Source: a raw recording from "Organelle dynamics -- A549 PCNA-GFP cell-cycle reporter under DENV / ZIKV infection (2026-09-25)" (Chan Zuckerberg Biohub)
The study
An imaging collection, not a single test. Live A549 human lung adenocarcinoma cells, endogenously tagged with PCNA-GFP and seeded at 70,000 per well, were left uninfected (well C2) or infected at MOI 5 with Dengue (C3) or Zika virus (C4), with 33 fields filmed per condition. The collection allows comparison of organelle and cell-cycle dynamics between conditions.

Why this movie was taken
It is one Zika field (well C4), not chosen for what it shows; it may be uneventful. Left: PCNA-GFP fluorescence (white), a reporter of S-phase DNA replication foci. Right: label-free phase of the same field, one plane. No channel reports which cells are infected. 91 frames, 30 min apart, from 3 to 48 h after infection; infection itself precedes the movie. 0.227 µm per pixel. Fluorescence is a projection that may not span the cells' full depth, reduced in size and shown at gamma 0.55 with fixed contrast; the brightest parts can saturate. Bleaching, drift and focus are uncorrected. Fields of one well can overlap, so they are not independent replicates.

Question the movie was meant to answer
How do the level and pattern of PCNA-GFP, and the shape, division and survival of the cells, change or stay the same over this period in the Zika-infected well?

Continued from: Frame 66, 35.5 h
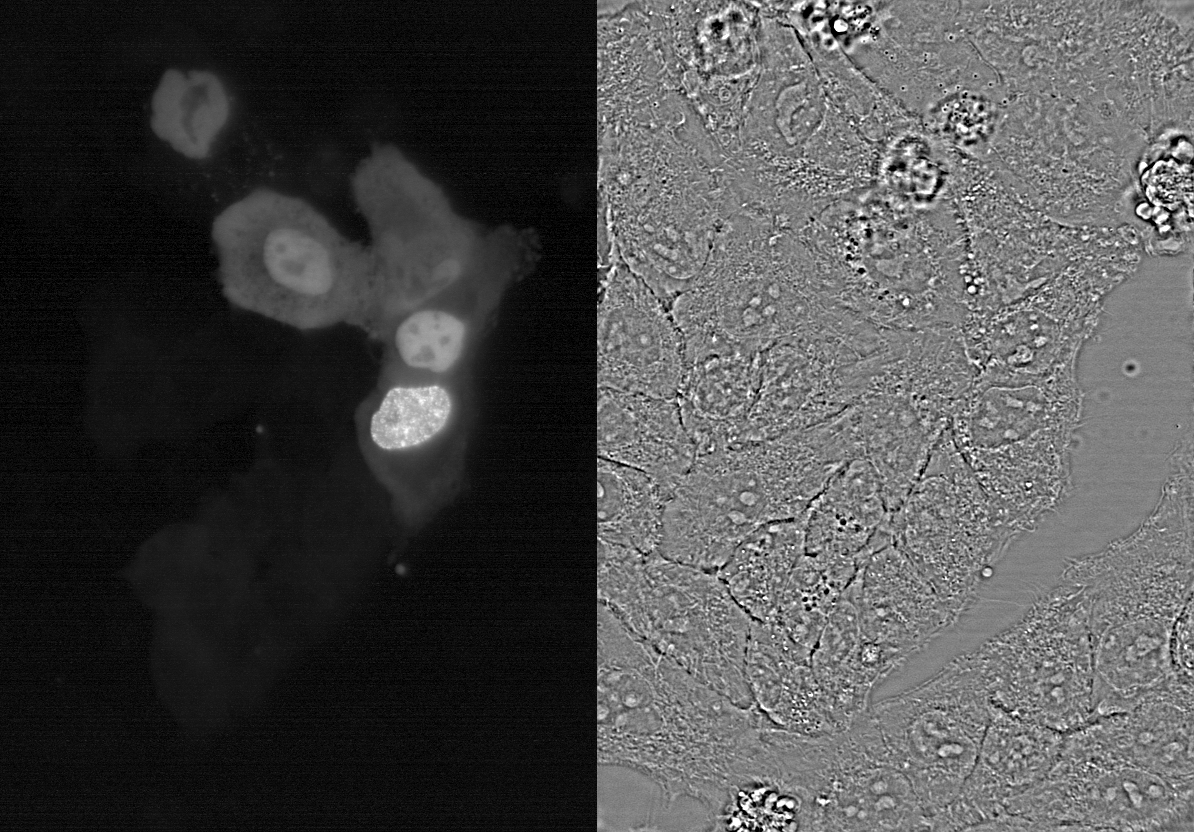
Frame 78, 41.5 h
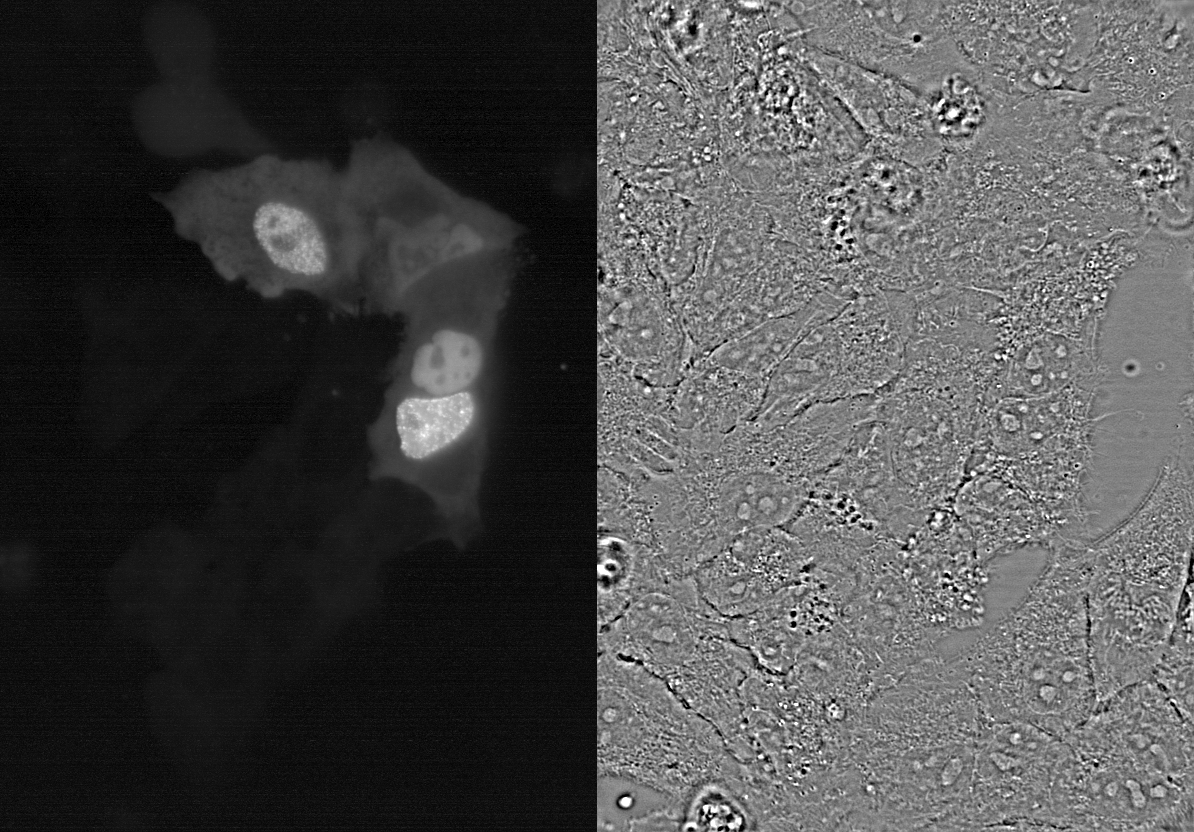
The left-pair daughter that kept its nuclear PCNA starts S phase between 38.5 and 39 h, about 18 h after division. Its even PCNA becomes coarse patches, then finer granules by 41.5 h, consistent with clamp loading. Its sister's nuclear outline, with nucleoli excluded, is faintly visible again by 38.5 h, so import has probably partly recovered. The right-hand replicating nucleus still holds foci 16 h after onset, without a clear late pattern. In an uninfected field of the same experiment, two daughters completed S phase in about 14 h through obvious coarse late foci, so this one looks slowed; its partner stays foci-free.

The upper cell, foci-free until 39.5 h, probably dies. At 40 h its nucleus shrinks and brightens while its edge retracts; at 40.5 h the nucleus is a compact, even ball without nucleoli; at 41 h its PCNA is dispersed, at about a quarter of its former nuclear level, through a swollen two-lobed body, and the phase texture there turns coarse and vesicular. Nuclear contraction before barrier loss, with no chromosome plate or respreading, fits death better than mitosis.

Other cells round at 38.5 and 39.5 h, probably dividing. The islands now meet across part of the gap, while granular cytoplasm becomes more prominent beside it and vesiculated cells persist.

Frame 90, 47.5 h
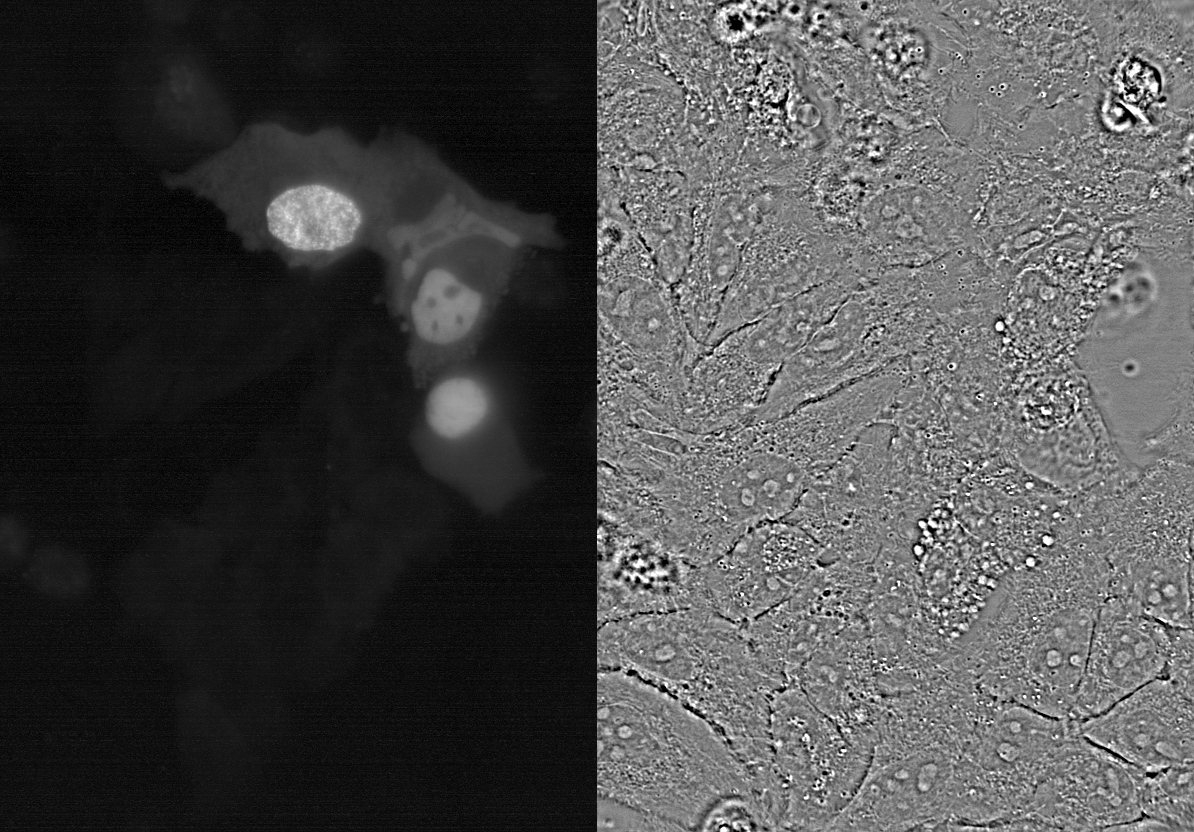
The right-pair daughter's replication foci fade gradually rather than coarsening. Their contrast falls from about 42.5 h and is close to its pre-S level by 45 h, 19–20 h after onset, while the nucleus keeps its size, level and nucleolus. A slow end of S phase or unloading of stalled clamps could do this. Collapse is a separate, later step: at 47 h the nucleus shrinks by about 40% in area and brightens, and at 47.5 h it is round and even with no visible nucleoli, while its body pulls away from its partner under coarse phase texture. The upper cell's nucleus contracted in the same way at 40–40.5 h, so early death is likelier than mitotic entry. The gap shows these two are separate cells.

The upper cell's dispersed PCNA stays dim and steady from 41 to 47.5 h in a body that slowly shrinks around a few granular remnants. The nuclear barrier is gone, but there is no second sudden loss of protein.

The replicating left-pair daughter's nucleus swells into a smooth oval with brighter, denser foci, so S phase continues 8–9 h in. Its dim sister's nucleus only slightly exceeds cytoplasm and deforms further, so import recovery is incomplete.

Elsewhere a cell is pinched in two at 42 h, and another rounds at 43.5 h and flattens by 44.5–45.5 h. A cell near the upper right retracts at 44 h, then stays rough and compact, probably dying. Death and cycling coexist; Zika's role remains unproven.

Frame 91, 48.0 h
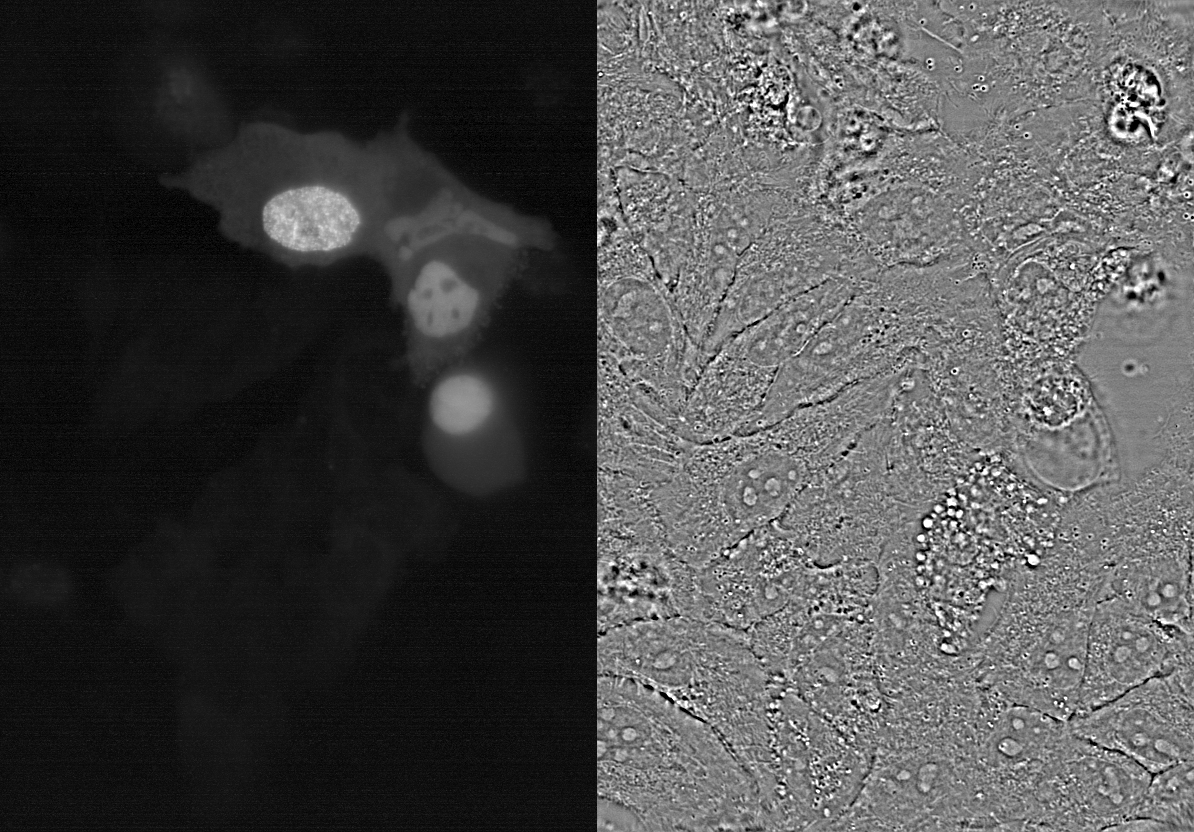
The right-pair daughter whose replication foci had faded is probably dying by swelling. In half an hour its angular, attached cytoplasm rounds into a smooth balloon, outlined in phase by a curved membrane beside the coarse, granular nuclear region. Its nucleus stays round and even, without foci or nucleoli. PCNA-GFP is retained and higher in the nucleus, so neither the nuclear barrier nor the plasma membrane has clearly failed. The cell looks dimmer overall, but rounding also dimmed the mitotic cell at 14.5 h, which recovered half an hour later, so this is not evidence of protein loss. The upper cell passed through the same contracted-ball stage before its PCNA dispersed, which favours death; a rounding cell approaching mitosis is not fully excluded.

Its partner remains foci-free with clear nucleoli, but a large PCNA-poor region presses against its nucleus. A perinuclear organelle or membrane mass, possibly viral, could do this. The left-pair daughter continues S phase about 9 h in, while its dim sister is unchanged.

Below, the vesicle-filled, PCNA-dark cell contracts and opens a small gap, suggesting growing stress or death. The movie ends with replication and death side by side; attributing death to Zika needs an infection marker as well as comparison with uninfected cells.

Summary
PCNA-GFP loads onto replicating DNA in S phase and disperses in G1 and G2, so nuclear foci report replication. Only a few A549 cells were bright enough to read. Two neighbours, in S phase at 3 h, lost their foci by about 11.5 and 15 h, then divided at 14.5–15 h and about 20.5 h. Their daughters diverged. One right-hand daughter entered S phase at about 25.5 h; its foci faded between about 42.5 and 45 h without a coarse late pattern, its nucleus contracted at 47 h and it ballooned by 48 h, while its sister never showed foci. One left-hand daughter lost most of its nuclear PCNA excess between 30.5 and 32.5 h; its sister began S phase at about 39 h and was still replicating at the end. The upper cell stayed foci-free until 39.5 h, its nucleus contracted at 40–40.5 h, and by 41 h its PCNA was dim and dispersed in a swollen body that persisted, probably dead. Around them, dark cells kept rounding and respreading, islands closed most of the gap, and persistent rough, vesiculated cells accumulated from 17 h.

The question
Partly. PCNA alternates between foci (3–14.5 h, 25.5–45 h, 39–48 h) and an even nuclear pattern, and nuclear level falls at mitosis and recovers with import. Cells therefore still replicate and divide for much of the period; the clearest PCNA-marked divisions are at 14.5–15 and 20.5 h, and dark cells still divide at 42 h. Later frames add abnormal outcomes: loss of nuclear PCNA in a spread cell (31–32.5 h), collapse of the upper cell (40–41 h) and of the replicating daughter (47–48 h). Probable deaths become more frequent, but roughness alone is ambiguous because several blebbing cells respread. Two uninfected fields sampled from the same experiment showed few rough bodies that persisted, while a second Zika field showed many. That fits virus-linked death, but the fields are few, infection is unmarked and no single cell's fate can be assigned to Zika.

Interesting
1. Sisters part ways: one keeps foci for 19–20 h without a coarse late pattern while the other shows none for 33 h after division. In one uninfected field, sisters entered S phase about 1 h apart and finished in about 14 h through coarse late foci. Replication stress and G1 arrest, perhaps from unequal damage or infection, could explain it; this is a guess from single pairs. Long foci-free nuclei are not Zika-specific, because an uninfected cell also stayed foci-free at every time sampled from 3 to 48 h. EdU pulses, γH2AX, p21 and viral-protein staining after tracking would test it.

2. A spread cell loses about three-quarters of its nuclear PCNA excess in two hours without rounding, then partly regains it. Its cytoplasm brightens only slightly, so a leaky envelope, impaired import and degradation all remain open. An NLS reporter with a lamin marker would separate these, compared with uninfected cells.

3. Two readable cells share a route: the nucleus contracts to an even ball without nucleoli and the cell swells; in the upper cell PCNA then disperses. Others break into coarse vesicles. Zika is reported to cause both apoptosis and paraptosis-like death with ER-derived vacuoles in other cells [PMC6971992], but that link is speculative here. Imaging an ER marker, caspase reporter and membrane-impermeant dye, with later envelope-protein staining, would test it.

